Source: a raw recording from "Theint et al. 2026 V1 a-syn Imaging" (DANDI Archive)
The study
The authors inject the primary visual cortex (V1) of Thy1-jRGECO1a mice with alpha-synuclein pre-formed fibrils, which seed aggregates, or a control solution. They image the awake mice through a cranial window over the following months, asking how this pathology affects spontaneous and visually evoked activity.

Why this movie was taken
It is one of many recordings across mice, time points and visual conditions, not chosen for what it shows. Mouse 308, awake and head-fixed, is seen 1 month after injection; the file does not say which injection it got. Two-photon imaging of upper V1 shows jRGECO1a, a red calcium indicator that brightens when neurons fire; it does not report aggregates. Left: fluorescence. Right: rise above each pixel's 30th percentile, 0% black to +60% white; faint flickering grain is photon noise. By protocol, gratings in one of 8 directions appear for 1 s, then 3 s of gray; onsets and directions are not in the file. The clip is 59.6 s, 150 frames about 0.4 s apart, each averaging 4 raw frames; brief events are blurred. Pixels are 1.1 µm. Frames are rigidly aligned, but motion in depth remains and bleaching is uncorrected.

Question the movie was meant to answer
Which neurons or processes, if any, change brightness while the mouse views gratings, and when?

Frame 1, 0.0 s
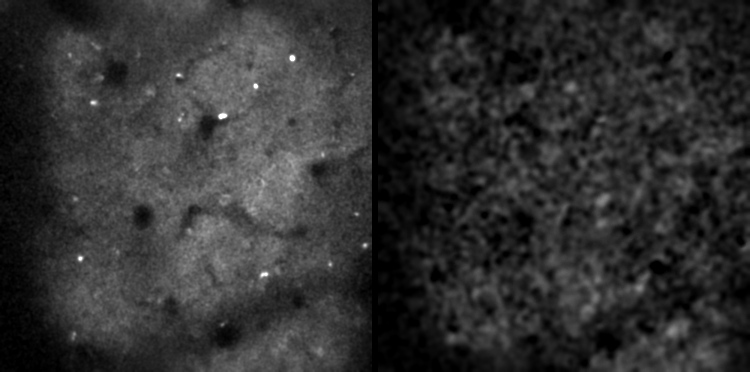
This is the upper layer of visual cortex in an awake mouse, where a dense neuropil of dendrites and axons carries jRGECO1a. When a neuron fires, calcium enters through voltage-gated channels and the indicator brightens within tens of milliseconds, then loses half its signal in roughly 0.1 to 0.2 s in these Thy1 lines (PMC6181368). In normal mouse V1, sparse subsets of excitatory neurons prefer particular grating directions, so each 1 s stimulus should recruit a different set, on top of activity driven by arousal and running. The experiment asks whether seeded alpha-synuclein changes this firing, but this mouse's injection is unknown and aggregates are not reported.

The labelled tissue is mostly continuous neuropil with few distinct cell bodies, suggesting a plane in or near layer 1. Blood vessels exclude the indicator, leaving round gaps where they probably cross the plane and branching dark tracks where they run along or above it. The small, intense puncta are probably indicator held in lysosomes, as reported in these lines (PMC6181368), or autofluorescent material.

The network is not silent: the neuropil sits about 10% above its baseline across most of the field, so many dendrites and axons may already share raised calcium. A few soma-sized patches stand slightly higher. One frame cannot separate firing from a focus difference or link either to a grating.

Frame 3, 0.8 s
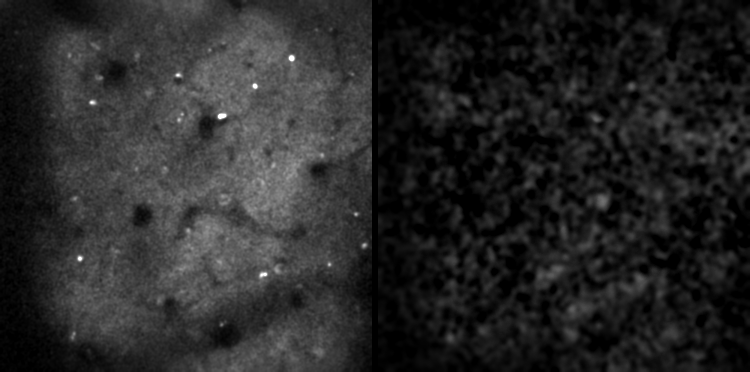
The neuropil loses almost half of its shared rise over these 0.8 s, from about 10% to 5%, and no cell or process shows a clear new calcium rise. The elevation thins out across most of the field, most at the upper margin. Calcium clearance after population activity just before the clip would explain this well, because the indicator decays within a few hundred milliseconds. A small shift in position probably adds to it, because some fine rings and small dark gaps sharpen in the fluorescence over the same interval.

One roughly soma-sized patch beside the branching vessel stays at about 20 to 25% in all three samples while its surroundings fade, which makes pure photon noise unlikely. It lies on a ring about 14 µm across with a dark centre, which fits a neuron's cell body whose nucleus excludes the indicator better than a dendrite. Its steadiness fits sustained weak firing or lingering calcium, but also a focus shift, and it shows no onset that could suggest a grating response. The other faint patches mostly change from sample to sample.

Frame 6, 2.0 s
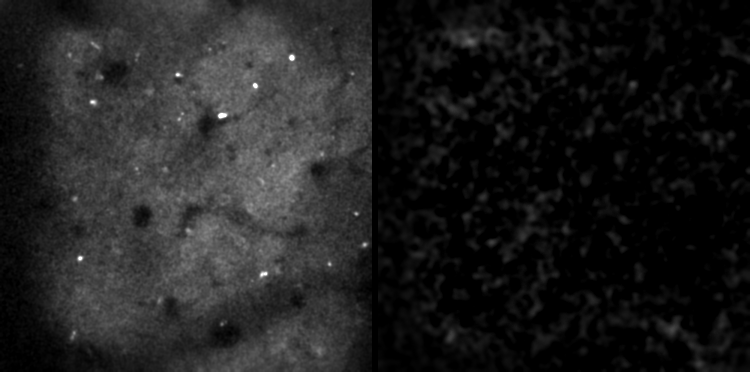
The neuropil falls to baseline and the tissue probably shifts at the same moment, while no neuron shows a convincing calcium response. The neuropil stays slightly elevated until 1.2 s, then falls almost everywhere by 1.6 s and stays low. Calcium clearance is fast enough for this, but anatomy changes too: small rings near the branching vessel fade, a short thin process near the upper-left vessel sharpens, and the central vessel's gap changes outline. Brain movement, perhaps from a postural adjustment or running, probably deepens the fall.

The steady patch beside the branching vessel loses its rise by 1.6 s, but a dimmer ring of the same size remains. The neuron has therefore not left the plane, and the loss could be the end of weak firing, a partial focus shift or both. A brighter or dimmer ring cannot by itself separate these, because calcium in the cytoplasm brightens the ring too.

By 2.0 s a faint patch rises near the upper-left edge, above the sharpened process. Local neuropil activity is possible, but newly focused tissue in a dim region would look the same.

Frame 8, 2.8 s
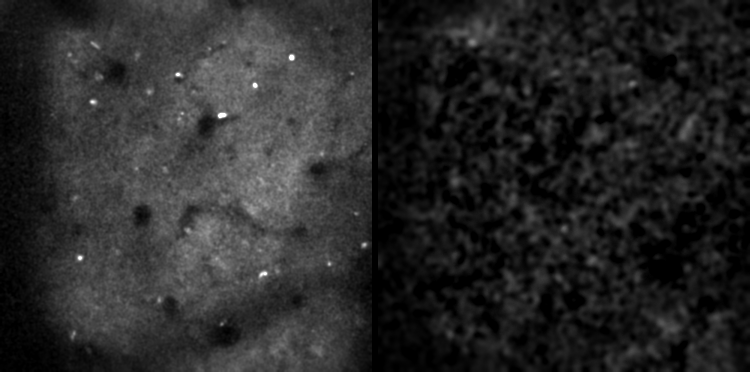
The neuropil brightens slightly across most of the field, in two steps at 2.4 and 2.8 s, reversing much of the earlier fall. Weak, broadly shared input, from arousal or a grating, could lift calcium in many fine dendrites and axons at once. Tissue returning toward its earlier depth could do the same: several small puncta near the right edge dim, while a cluster beside the central vessel becomes clearer.

One intense punctum right of that vessel now sits slightly above baseline in all three samples, which corrects my statement that the puncta show no matching rise. If it is lysosomal or autofluorescent material, it should not follow spikes, so its rise favours movement.

The patch near the upper-left edge persists and strengthens a little, but it still lies against the newly sharpened process. An elongated patch toward the right appears only at 2.8 s, possibly a dendrite, and needs another sample. No neuron shows a clear response.

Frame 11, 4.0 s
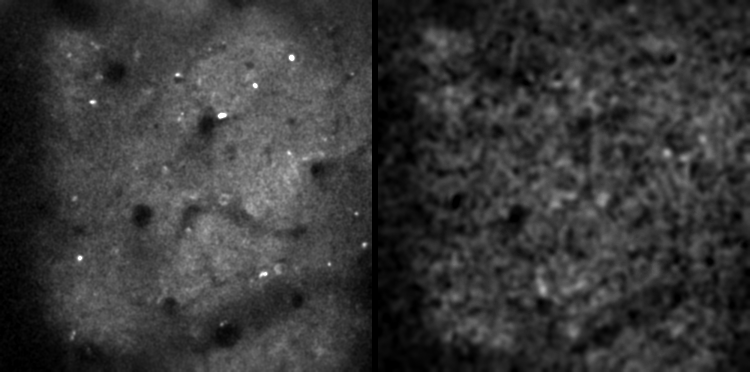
The neuropil brightens together across most of the field, probably a real, broadly shared rise in calcium. It jumps from about 6% to 13% between 2.8 and 3.2 s, when the intense puncta and the process near the upper-left vessel change little, so movement explains it less well than the earlier swings. Arousal or a grating could drive many dendrites and axons at once, but without onset times I cannot choose. The rise peaks at 3.6 s and eases slightly by 4.0 s.

The tissue then shifts: by 4.0 s the process fades, puncta appear beside the right-hand vessel, and small rings become clearer near the branching vessel and lower puncta. The neuron beside the branching vessel brightens with the neuropil and exceeds it, from 11% at 2.8 s to 30% at 4.0 s. Its ring never fully left, so weak firing along with the population is as plausible as refocusing.

Thin streaks toward the right, mostly confined to single samples, could be dendrites briefly active or crossing the plane. The elongated patch from 2.8 s does not persist.

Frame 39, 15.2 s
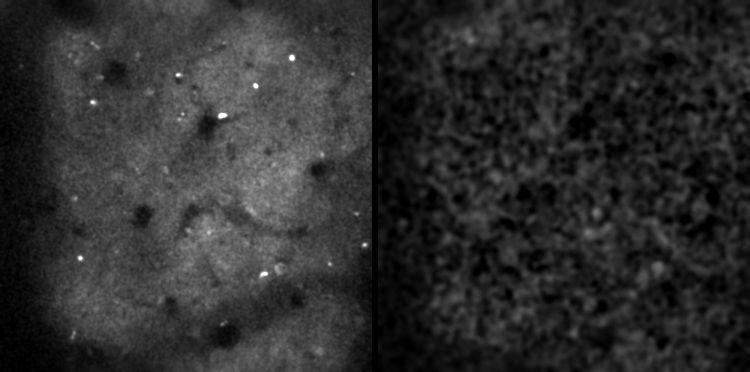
The neuropil now rises and falls repeatedly, and two neurons brighten beyond it. Its shared signal drops by 4.8 s, builds from 6.0 s to a peak at 7.6 s, collapses by 8.4 s, then rises weakly at 9.6 s and strongly at 11.2 to 12.0 s and 15.2 s. The rises at 7.2, 11.2 and 15.2 s come 4 s apart, as the protocol's cycle would predict, so grating drive is plausible, though arousal or movement could contribute.

The neuron beside the lower puncta gives the clearest calcium response so far. It climbs from 6.0 s to about 40% at 6.8 s and loses most of that by 7.6 s, just as the neuropil peaks. The large punctum beside it hardly changes and the ring keeps its roughly 14 µm outline, so firing explains this better than refocusing. It brightens again at 10.8 to 11.6 s and, in an uneven series, from 12.8 to 15.2 s, mostly while the neuropil is quiet.

The neuron beside the branching vessel instead follows the neuropil. It reaches 30% at 7.6 s and 40% at 12.0 s, then fades by 12.8 s, a course compatible with a brief burst of spikes followed by calcium clearance. A neighbouring ring changes far less at 12 s, which favours activity, though some refocusing remains possible.

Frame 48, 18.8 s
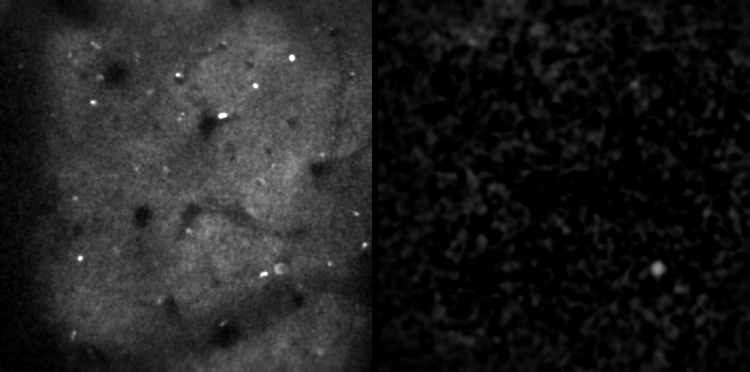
The neuropil loses its shared elevation between 15.2 and 16.8 s and stays low, with the upper margin emptying a little ahead of the rest. Calcium clearance could explain much of this, but a depth shift probably contributes, since dark vessel tracks toward the right sharpen and puncta between the upper-left and central vessels dim as it falls.

The neuron beside the branching vessel brightens to about 25% at 16.0 s, while the neuropil is already declining, then weakens through 16.4 and 16.8 s. Its outline remains visible as the rise fades, so a small calcium transient is plausible. By 17.6 s only a trace of the outline is left.

The neuron beside the lower puncta falls to baseline from 16.0 to 17.6 s, then brightens at 18.4 s and reaches 25% at 18.8 s against quiet neuropil. The large punctum next to it does not brighten in step, so renewed firing now looks likelier than refocusing. This rise starts while the shared signal is low, so it cannot be tied to a grating.

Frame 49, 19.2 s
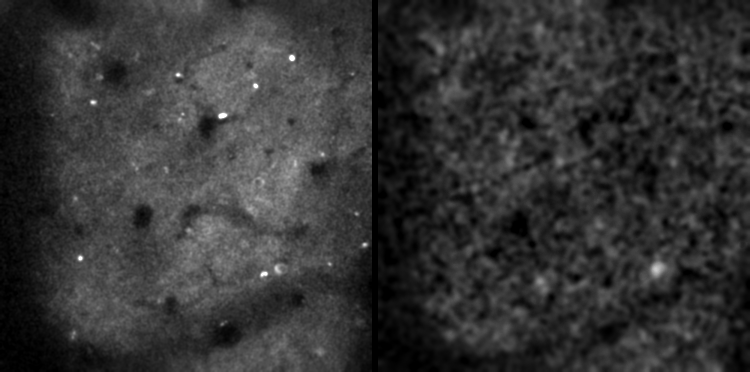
The neuropil rises together across almost the whole field within one 0.4 s sample, from under 2% to about 11%, ending the quiet stretch that began around 16.4 s. The intense puncta hardly brighten, so this is not a uniform gain change. Shared calcium entry into dendrites and axons, from a grating or arousal, could rise this fast. Depth also shifts, however: the vessel track at the right fades, the right end of the branching vessel darkens and a short process near the right-hand vessel sharpens, so movement may contribute.

The neuron beside the lower puncta stays elevated and brightens further, to almost 40%, but by about as much as its surroundings. It therefore shows no extra response to whatever drives the neuropil, and its own excess of about 25% carries over from before the surge. Its ring is clear, with a dark interior, as expected of indicator in the cytoplasm around an unlabelled nucleus. A weaker patch left of it, above a small vessel gap, is new and needs another sample.

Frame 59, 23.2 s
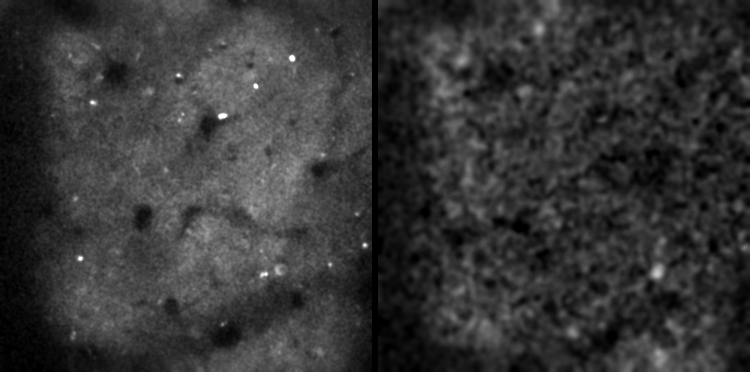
The neuropil is probably responding to the gratings. Its shared elevation fades by 20.0 s, almost vanishes at 20.4 s, recovers weakly at 22.0 s, then surges by 23.2 s. That surge begins 4 s after the previous one, the stimulus cycle, and those beginning at 7.2, 11.2 and 15.2 s fit the same clock. Periodic visual drive now looks likelier than spontaneous arousal, although movement locked to each grating could contribute. The vessel gaps gain far less fluorescence than the tissue around them, which argues against stray screen light.

The neuron beside the lower puncta does not follow that clock. It falls to baseline by 20.4 s, brightens from 22.0 s to about 26% at 22.4 s while the neuropil is still low, and stays high as the surge arrives. A fainter ring of the same size persists through most of the quiet samples, and the punctum beside it does not change with it, so a bout of firing explains this better than movement in and out of focus. The weaker patch left of it fades by 20.4 s. New patches near the upper-left process and lower-right tissue appear only at 23.2 s.

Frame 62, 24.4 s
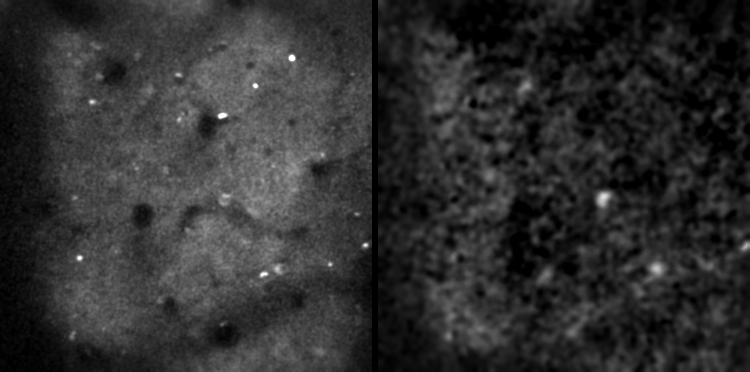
The neuron beside the branching vessel brightens strongly as the neuropil surge passes its peak. It exceeds its surroundings only slightly at 23.2 s, reaches about 32% at 23.6 s and 40% by 24.4 s, so it is not simply sharing the population's rise. Its trailing onset also fits its smaller rises near 4, 12 and 16 s. Tissue position changes over the same samples, however: puncta between the upper-left and central vessels change in opposite directions. Part of the increase may therefore be refocusing, with extra calcium from firing added.

The neuropil peaks at 23.6 s and then eases by only about a third. Unlike earlier surges, which had mostly gone by 1.2 s after onset, it still holds about 8% at 24.4 s, lower at the upper margin and higher in the lower and left tissue. A longer-lasting drive such as arousal or running would hold calcium up this way, and tilted tissue would make the loss uneven. The neuron beside the lower puncta stays near 35% throughout. The upper-left and lower-right patches from 23.2 s fade by 24.4 s.

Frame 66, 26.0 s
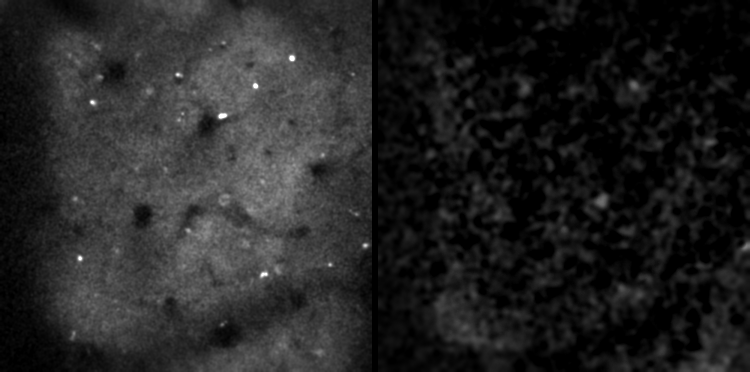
Both neurons hold a strong signal for over a second, then drop together with the neuropil between 25.6 and 26.0 s. The one beside the branching vessel rises to about 45% at 25.2 s and halves to 20% at 26.0 s. The one beside the lower puncta also peaks near 45% at 25.2 s and falls to 5%. Calcium clearance is fast enough for such a fall, and a shared drop in drive could stop both, but the static puncta also change more than usual in this step, with some emerging near the upper-left and branching vessels. Movement therefore probably sharpens the drop.

The ring beside the branching vessel remains visible at 26.0 s, dimmer and rounder, so this is not the clean decay in focus that would establish firing.

The neuropil does not decay evenly. The lower tissue holds near 10% to 25.2 s while the upper margin empties to about 2%, and by 26.0 s the whole field is down to about 3%. Tilt of the tissue in depth would produce such a gradient. The next grating is expected near 27 s if the 4 s rhythm holds.

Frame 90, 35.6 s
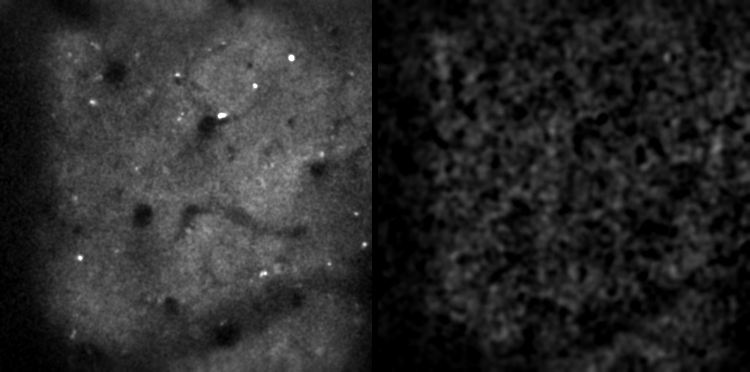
The neuron beside the branching vessel reaches its strongest signal, about 50% from 27.2 to 28.0 s, as the neuropil surges on the next stimulus cycle. It dips at 28.8 s, holds near 30% to 30.4 s and is gone by 32.8 s. The neuron beside the lower puncta joins briefly at 28.0 to 28.4 s. The mouse probably moves or runs here, because the puncta smear at 28.8 s, the largest displacement so far. State-dependent firing and a changed focal depth could therefore both prolong the first neuron's episode.

The neuropil keeps the rhythm, surging at 27.2 to 28.4 s, more weakly at 31.2 to 32.0 s and again at 35.2 s, with small rebounds at 29.6 and 33.2 s. A sideways shift of about 1 µm accompanies the last surge, leaving paired bright and dark edges beside the puncta.

From 32.8 s the neuron beside the lower puncta brightens alone, peaks near 32% at 33.6 s and fades by 34.8 s, while its surroundings and the neighbouring punctum stay steady. This is a convincing calcium transient. A soma-sized patch near the upper-right edge behaves similarly: it appears at 32.4 s and fades over about 1.2 s, probably brief firing outside the surges.

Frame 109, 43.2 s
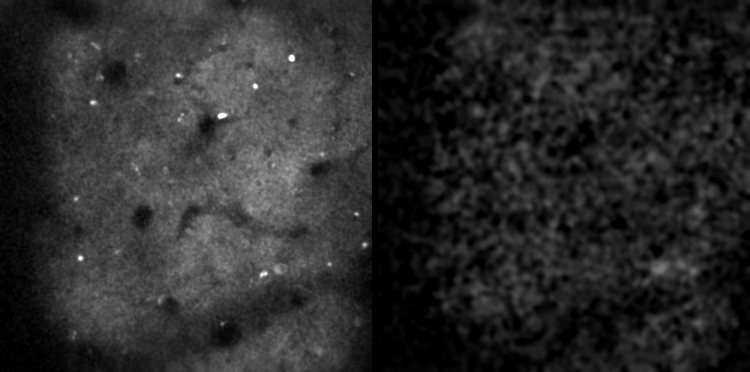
The neuropil holds its 4 s rhythm: it rises at 39.2 to 39.6 s, sinks almost to baseline by 40.4 s, and surges again between 42.8 and 43.2 s. Shared calcium entry driven by each grating still fits. The intense punctum toward the upper right, which should not follow spikes, stays at nearly the same brightness through both the quiet and the surging samples. It merely stands out at 40.0 and 42.4 s because the neuropil around it darkens, so it gives no sign that the rhythm is movement. Other puncta, between the upper-left and central vessels, do dim as the neuropil empties at 40.4 s, so some depth movement accompanies the fall.

Smaller rebounds at 37.6 and 41.2 s, strongest in the upper tissue, fall about 2 s after each surge begins and are gone within a second. A response after grating offset, arousal or tilting tissue could cause them.

The neuron beside the lower puncta brightens to 24% at 37.6 s, with the first rebound, and again to 24% at 43.2 s with the surge, each time above its surroundings. Brief firing is likely. A weaker patch to its right needs another sample.

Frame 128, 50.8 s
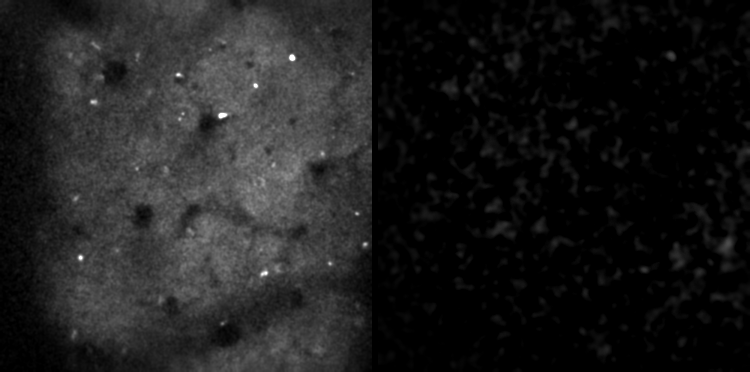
The neuron beside the lower puncta fires apart from the neuropil here. It holds about 20% from 45.6 to 46.8 s, while the neuropil rebounds weakly and settles, drops to its surroundings at 47.2 s just as the next surge begins, then rises again to 23% at 48.0 s and is lost by 48.8 s. The punctum beside it does not follow these swings, so repeated bouts of firing fit better than refocusing, and their timing does not suggest a grating response.

The neuropil completes another 4 s cycle, more weakly than usual. It falls from its last surge to baseline by 44.4 s, rises from 46.8 s to only about 5% at 47.6 s, and sinks almost to baseline by 48.4 to 48.8 s. Calcium clearance fits that fall. The upper-right punctum keeps nearly constant brightness and only stands out against the darker tissue, but puncta between the upper-left and central vessels dim then, so a depth shift probably adds.

Rebounds at 45.6 and 49.6 s again come about 2.4 s after each surge begins. Arousal, a delayed response after grating offset or tissue settling could cause them. The patch near the upper-right edge reappears at 49.6 s only, too briefly to establish firing.

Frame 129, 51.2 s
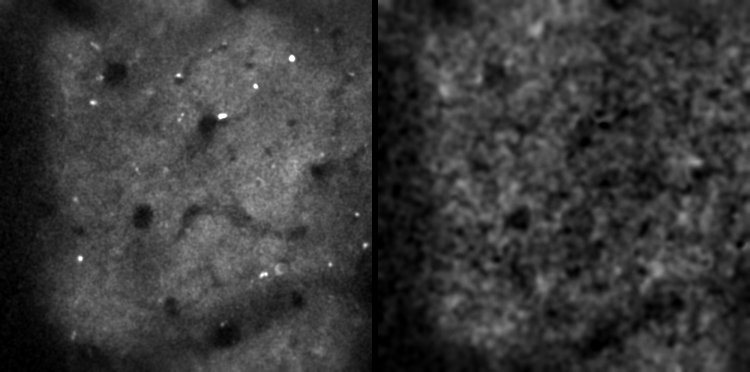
The neuropil surges again, almost certainly on the same stimulus clock. From about 1% at 50.8 s, it rises to about 13% across nearly the whole field within one sample, 4 s after the surge began at 47.2 s. Spontaneous arousal would be unlikely to keep such regular time, so each grating probably drives calcium into many dendrites and axons at once. The larger vessel gaps stay dark, as expected if the signal comes from labelled tissue rather than screen light, and the intense upper-right punctum gains only a few percent, so the brightening is not a change of gain.

The tissue also shifts slightly in the same step. The left-hand and central vessel gaps become crisper, while the small rings near the branching vessel fade, so movement locked to the stimulus may supply part of the rise.

The neuron beside the lower puncta brightens to about 30%, twice the level of its immediate surroundings, with a clear ring and dark nucleus. It may therefore fire with the population on this cycle, although one sample cannot show the decay. No other cell clearly stands out.

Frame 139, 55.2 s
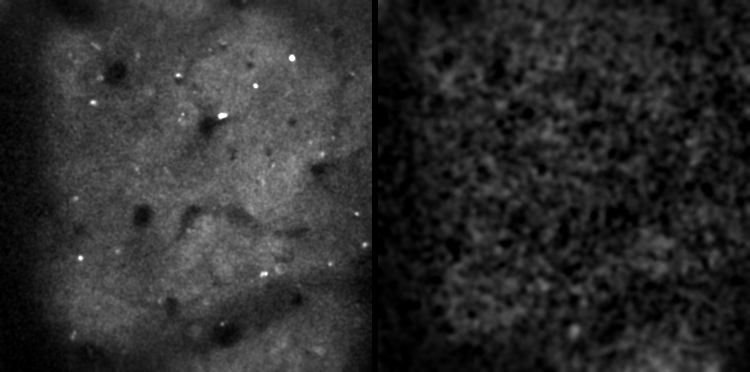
The neuropil completes another 4 s cycle. Its rise has already fallen substantially by 52.0 s, reaches its lowest level at 52.4 to 52.8 s, most completely toward the upper and right tissue, and returns across the field by 55.2 s. Shared grating drive followed by calcium clearance still fits. The upper-right punctum stands out at 52.4 s only because the neuropil around it has darkened, since its own brightness hardly changes. Puncta between the upper-left and central vessels do dim, so a depth shift probably deepens the fall. The new rise is weaker than at 51.2 s, about 8% against 13%. A less effective grating direction, adaptation or a different depth could explain that; gradual bleaching alone would hardly cause so abrupt a change.

A weak rebound at 53.6 to 54.0 s, mainly in upper tissue, is gone by 54.4 s. It comes within half a second of earlier rebounds in the cycle, so a response after grating offset remains possible.

The neuron beside the lower puncta shows only small rises, at 54.0 s and 55.2 s. A soma-sized patch left of the lowest vessel gap brightens to about 20% at 55.2 s, well above its surroundings. Its round body becomes clearer in fluorescence, which firing or refocusing could both produce.

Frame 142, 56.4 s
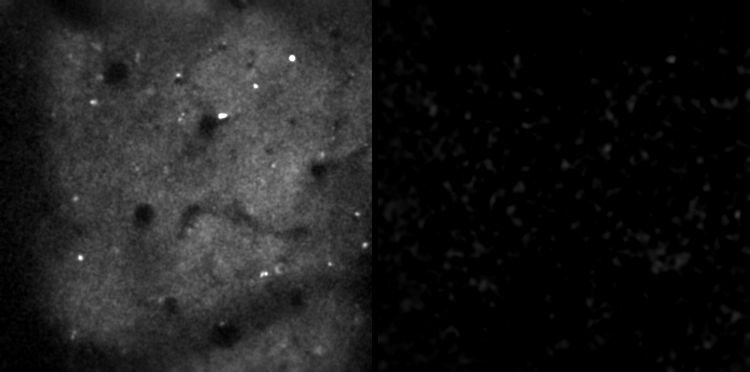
The neuropil gives up its latest shared rise over about 1.2 s. It fades stepwise at 55.6 and 56.0 s, emptying early along the upper margin, and lies close to baseline almost everywhere by 56.4 s. A graded decline like this suits calcium being cleared from many dendrites and axons after a brief grating response. Depth shifts too: the left-hand and central vessel gaps become crisper and puncta between the upper-left and central vessels dim, so movement probably deepens the fall. The upper-right punctum does not brighten and only becomes conspicuous against darker tissue.

The neuron beside the branching vessel brightens to about 16% at 55.6 and 56.0 s, while the neuropil around it is already fading, and is back at baseline by 56.4 s. It again trails the shared surge by several tenths of a second, as in its earlier rises, which suggests a weak response to this grating, although refocusing could contribute.

The neuron beside the lower puncta keeps a visible ring at 56.4 s with only a faint rise, so it lies in the plane without firing strongly. The soma-sized patch left of the lowest vessel gap has mostly faded by 55.6 s. A patch near the small lower vessel gap lasts one sample, too briefly to establish firing.

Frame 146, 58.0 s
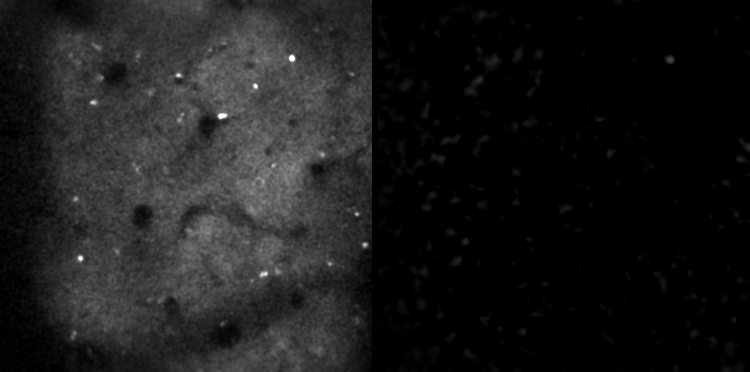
The neuropil rebounds weakly between gratings, then settles at baseline. Its signal lifts toward the right at 56.8 s, spreads across much of the upper and right tissue at 57.2 s and shifts toward the upper left and centre by 57.6 s. Even at its peak it reaches only about 2%, and by 58.0 s almost all of it is gone. This rebound comes about 2 s after the surge at 55.2 s, close to the earlier mid-cycle ones, so a delayed response after grating offset regains some plausibility, as does stimulus-locked settling of the tissue.

The final loss is small enough for calcium clearance, but movement may add to it, because small rings above the branching vessel and a short process near the upper-left vessel sharpen. The upper-right punctum keeps the same brightness and stands out only because the tissue around it is dark.

The neuron beside the lower puncta rises faintly to 12% at 57.6 s and is back at baseline by 58.0 s. A brief, weak calcium transient fits, and a dimmer ring remains, so the paired dimming of ring and rise does not by itself show a focus change.

